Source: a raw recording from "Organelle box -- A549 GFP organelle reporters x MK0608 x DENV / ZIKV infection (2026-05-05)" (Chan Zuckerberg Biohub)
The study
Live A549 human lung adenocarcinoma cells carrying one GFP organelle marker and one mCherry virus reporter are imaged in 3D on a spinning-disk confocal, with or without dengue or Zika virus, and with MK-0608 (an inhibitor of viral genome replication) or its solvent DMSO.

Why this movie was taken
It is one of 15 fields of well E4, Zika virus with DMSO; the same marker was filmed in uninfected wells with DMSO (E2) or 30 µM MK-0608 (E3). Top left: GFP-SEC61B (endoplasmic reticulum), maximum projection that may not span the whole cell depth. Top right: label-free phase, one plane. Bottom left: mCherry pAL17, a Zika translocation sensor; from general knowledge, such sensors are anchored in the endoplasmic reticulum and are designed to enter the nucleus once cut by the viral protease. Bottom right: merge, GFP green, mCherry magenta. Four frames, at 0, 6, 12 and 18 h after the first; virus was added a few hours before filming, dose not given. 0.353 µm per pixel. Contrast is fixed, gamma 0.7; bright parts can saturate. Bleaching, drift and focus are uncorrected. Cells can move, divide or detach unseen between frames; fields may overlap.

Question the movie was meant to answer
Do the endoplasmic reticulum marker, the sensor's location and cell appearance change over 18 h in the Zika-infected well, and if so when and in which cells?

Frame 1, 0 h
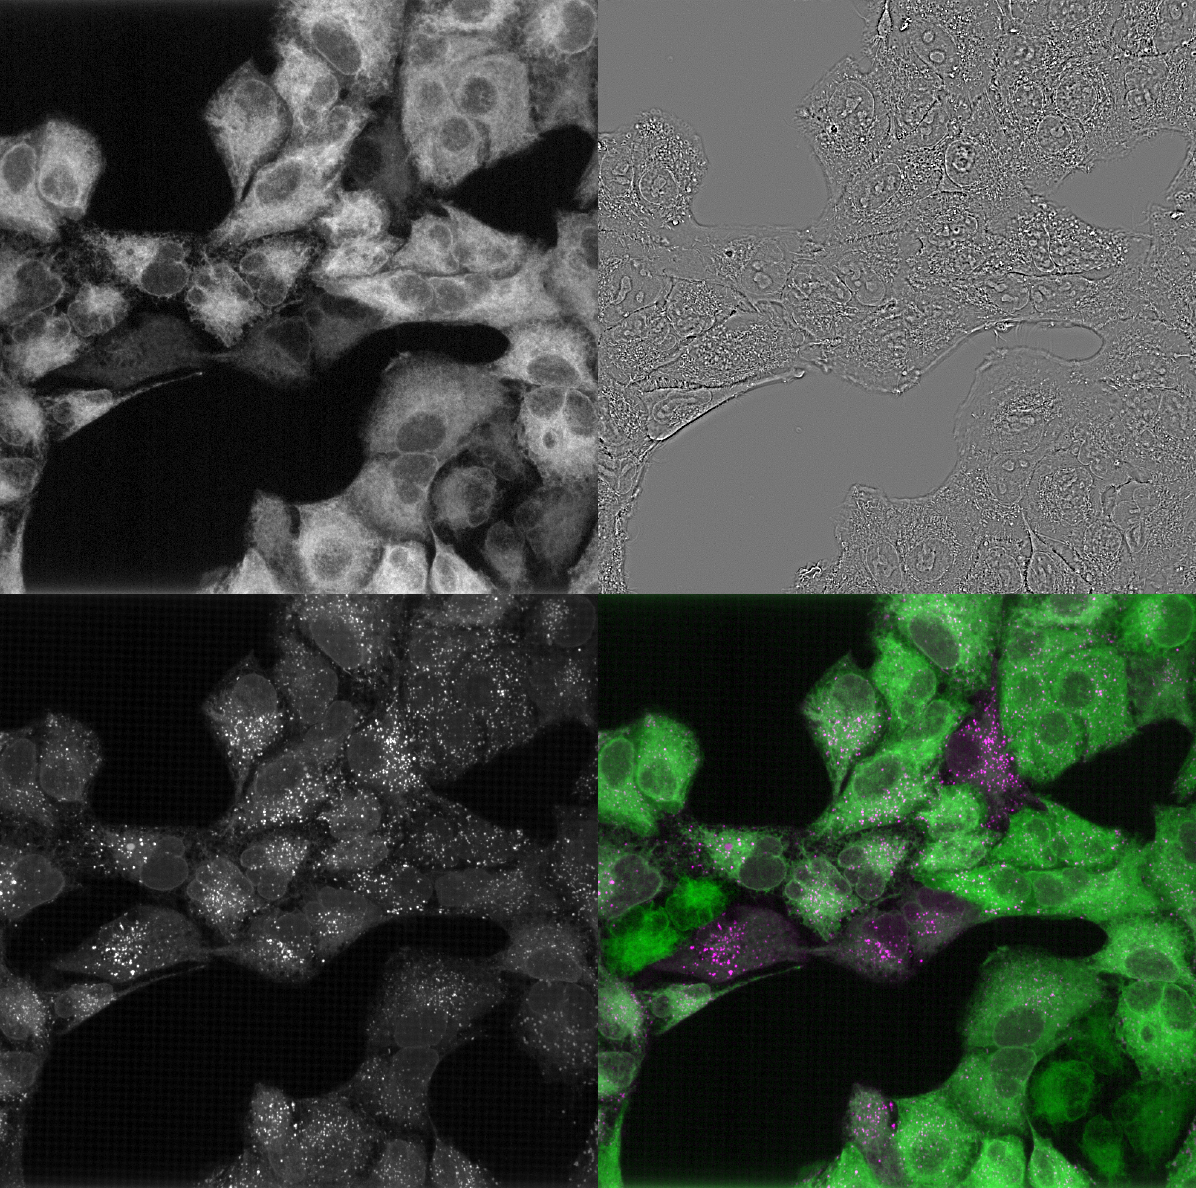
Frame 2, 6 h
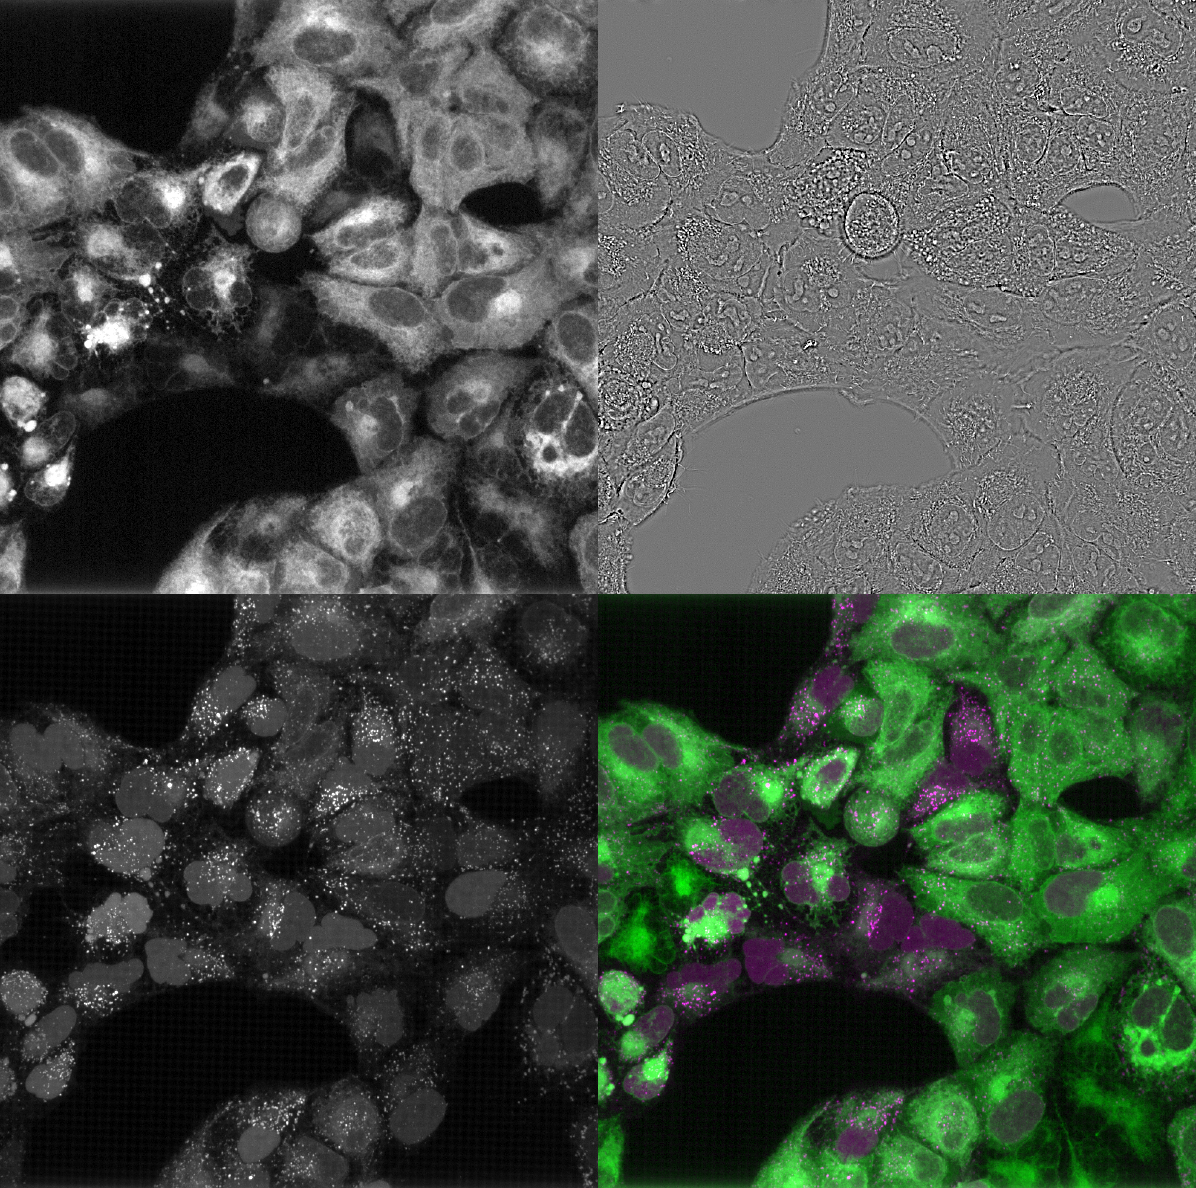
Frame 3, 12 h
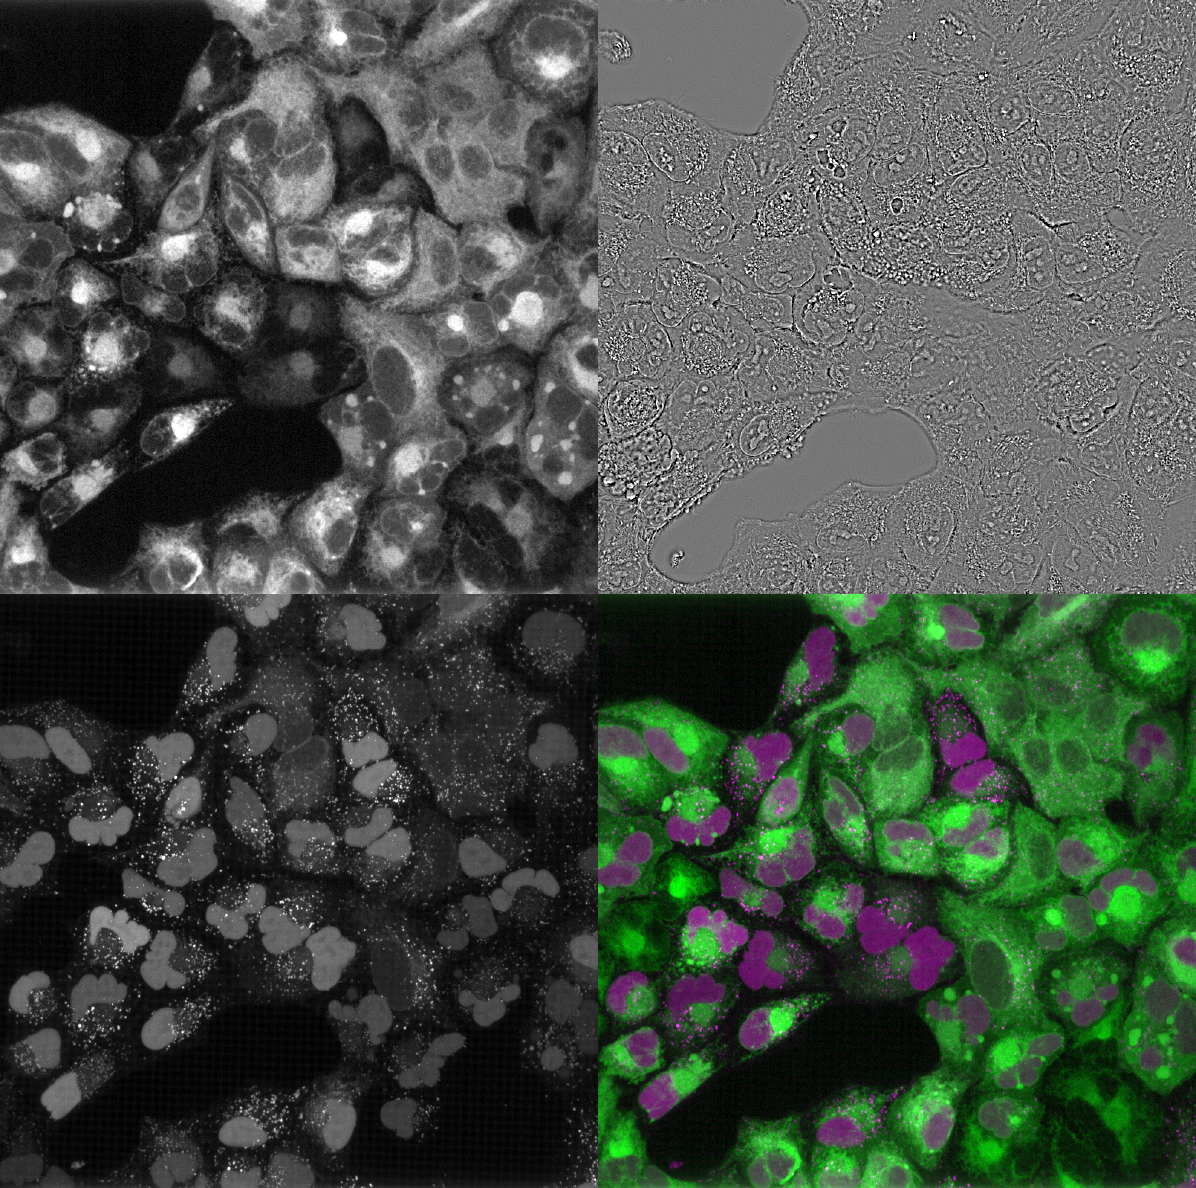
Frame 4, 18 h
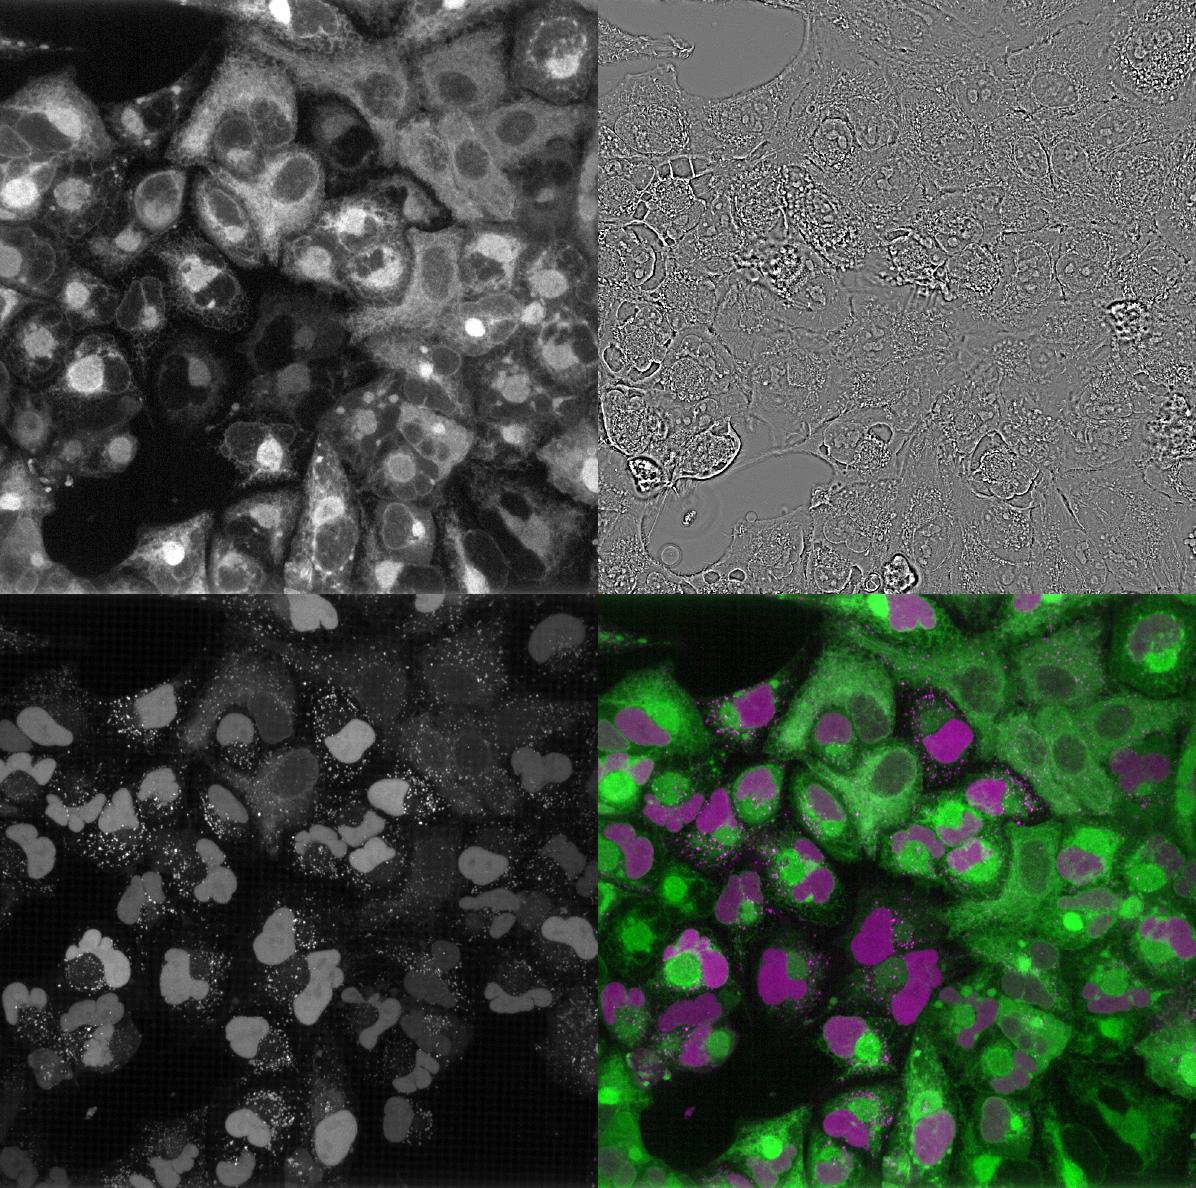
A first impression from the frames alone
Fragmented ER appears to coarsen into one smooth ball held in a flower-shaped nucleus. Frames: a left-hand cell with clumped, granular SEC61B at 6 h is probably the cell with a finer granular mass at 12 h and a smooth, sharply bounded ball at 18 h, with several nuclear lobes around it. Other infected cells follow the same order from loose juxtanuclear gathering to a round body. Knowledge: Zika ER clusters have been reported to merge into one perinuclear compartment. Inference: the rounding looks like coalescence towards minimal surface, as in a cohesive membrane condensate or a tightly caged organelle, rather than simple crowding of ER tubules. Identity across 6 h gaps is likely but not proven.

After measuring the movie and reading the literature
Infected cells gather their ER into one ball
In one Zika-infected culture of lung cells the endoplasmic reticulum gathers over 18 hours into compact rounded bodies beside often dented nuclei, resembling a known viral factory, but four frames cannot show whether fragments fuse to make them.

The tests that the droplet idea needs, fusion seen minute by minute, shape relaxation and marker mobility, cannot be run on four frames six hours apart. What can be measured is mixed on the route and clear on the end state.

Zika virus builds its replication sites from the endoplasmic reticulum. The first reader saw one cell's ER pass from clumps to a smooth ball cupped by a lobed nucleus. That cell is probably the same in three frames. Its ER outline becomes rounder (circularity 0.60, 0.58, 0.87) and the bright lumps around it are gone by 18 h. The interior does not become measurably smoother, and 36% of it is saturated at 6 h.

Large round ER bodies number 1, 14, 30 and 54 over the four times in four infected fields, and none in eight frames of two uninfected fields. Other cut-offs change the later totals (7-15, 22-33, 44-54) but not the pattern. At 18 h 48 of 54 lie near sensor-bright nuclear signal, against 42-50% of random in-cell positions. All four fields come from one well, so infection as the cause is inferred from one culture.

The route differs between cells, or is seen too coarsely. Besides the named cell, one cell in another field shows bright lumps at 6 h and a single ball at 18 h, with uncertain identity. Cells B, C and Y gather from a broad mass with no lumps seen. Only two of six masks followed from 6 to 18 h clearly round up, two become less round, and texture falls in one of six. Small compact bodies rise, 15 to 122 in total; new ones may form as infection spreads, so this does not disprove merging, but it shows no general coarsening. A maximum projection could overlay or lose bodies in single cells.

The end state is known. Zika condenses ER into a toroidal or spherical viroplasm beside a bean-shaped nucleus by 24 h (PMC8699624). Two-minute imaging has shown ER clusters merging into compartments of 50-300 µm² (PMC10754076). These papers differ on microtubules: needed for normal organisation in the first, not for compartment dynamics in the second. The record has no paper.

Verdict: a known viral factory maturing is the likely reading (about 85%). Droplet-like coalescence is untested and unlikely on this evidence (about 10%; with cohesion also shaping the nucleus, 8%).

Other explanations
1. Direct pull-in of ER without merging: suggested in cells B and C (little sensor of their own, infection inferred), D (one body already at 6 h; earlier state unseen) and Y. About 50% as the main route. Against: cells A and X, with bright separate lumps at 6 h.
2. Shape set by a microtubule, vimentin or centrosome scaffold: about 50%, not exclusive; published for microtubules and centrosome, unlabelled here.
3. The granular and smooth states are different cells: about 15% for A, higher for X.
4. Saturation, gamma or display: explains the solid white look at 6 h (36% saturated), under 10% as the cause of the end state; linearised intensities and fixed contrast were used and controls score zero.
5. Maximum projection: can overlay separate bodies into one, or hide lumps that leave the depth. It could produce the apparent merging in single cells (about 20%); less likely the count difference, as controls are projected the same way, although cell rounding could add to it. No z-stack was available to test this.
6. Stress, death or marker overexpression: under 10% for the population; very bright uninfected cells give no large round body. Globules around A at 6 h could be debris.

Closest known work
Nearest: PMC8699624 (opened, passages read). Zika condenses ER into one large compartment beside the nucleus, mature in 23% of infected cells at 12 h and 79% at 24 h, toroidal (60%) or spherical (19%), with a bean-shaped nucleus. Same: compact round ER body, dented nucleus. Differs: SNB19 cells, mainly toroids.
PMC10754076 (opened, passages read): 2-min super-resolution imaging shows Zika ER clusters growing, merging and converging into compartments of 50-300 µm². Same: the proposed merging route and size. Differs: another ER marker, real time resolution; no liquid-like relaxation in the passages read.
PMC13517270 (opened, passages read): NS3 alone makes a mostly spherical ER compartment.
PMC7708840 (opened, passages read): SEC61B-GFP dense perinuclear crescent in fixed Zika-infected U87 cells.
PMC10766649 (opened, passages read): perinuclear SEC61B aggregation needs SUN2.
PMC9640912 (opened, passages read): dengue cleavage reporter, perinuclear ER signal rises.
PMC11915877 (opened, passages read): JEV NS1 concentrates ER.
Left as new: only the A549/GFP-SEC61B example at 6 h spacing; no new mechanism.

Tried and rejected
Local-median segmentation also marked perinuclear ER in uninfected cells (10-31 large objects per frame) and was dropped. Edge slope returned no value. Ray-based radius showed no rounding. Texture could not test smoothing in A because of saturation. Masks of E and F at 18 h, and cell R between frames, are not reliably the same body or cell; their values are reported but not relied on. Nuclear dent depth was seen, not measured. Not possible here: fusion tracking, bleaching, z-stack check, viral labelling, independent infected wells.

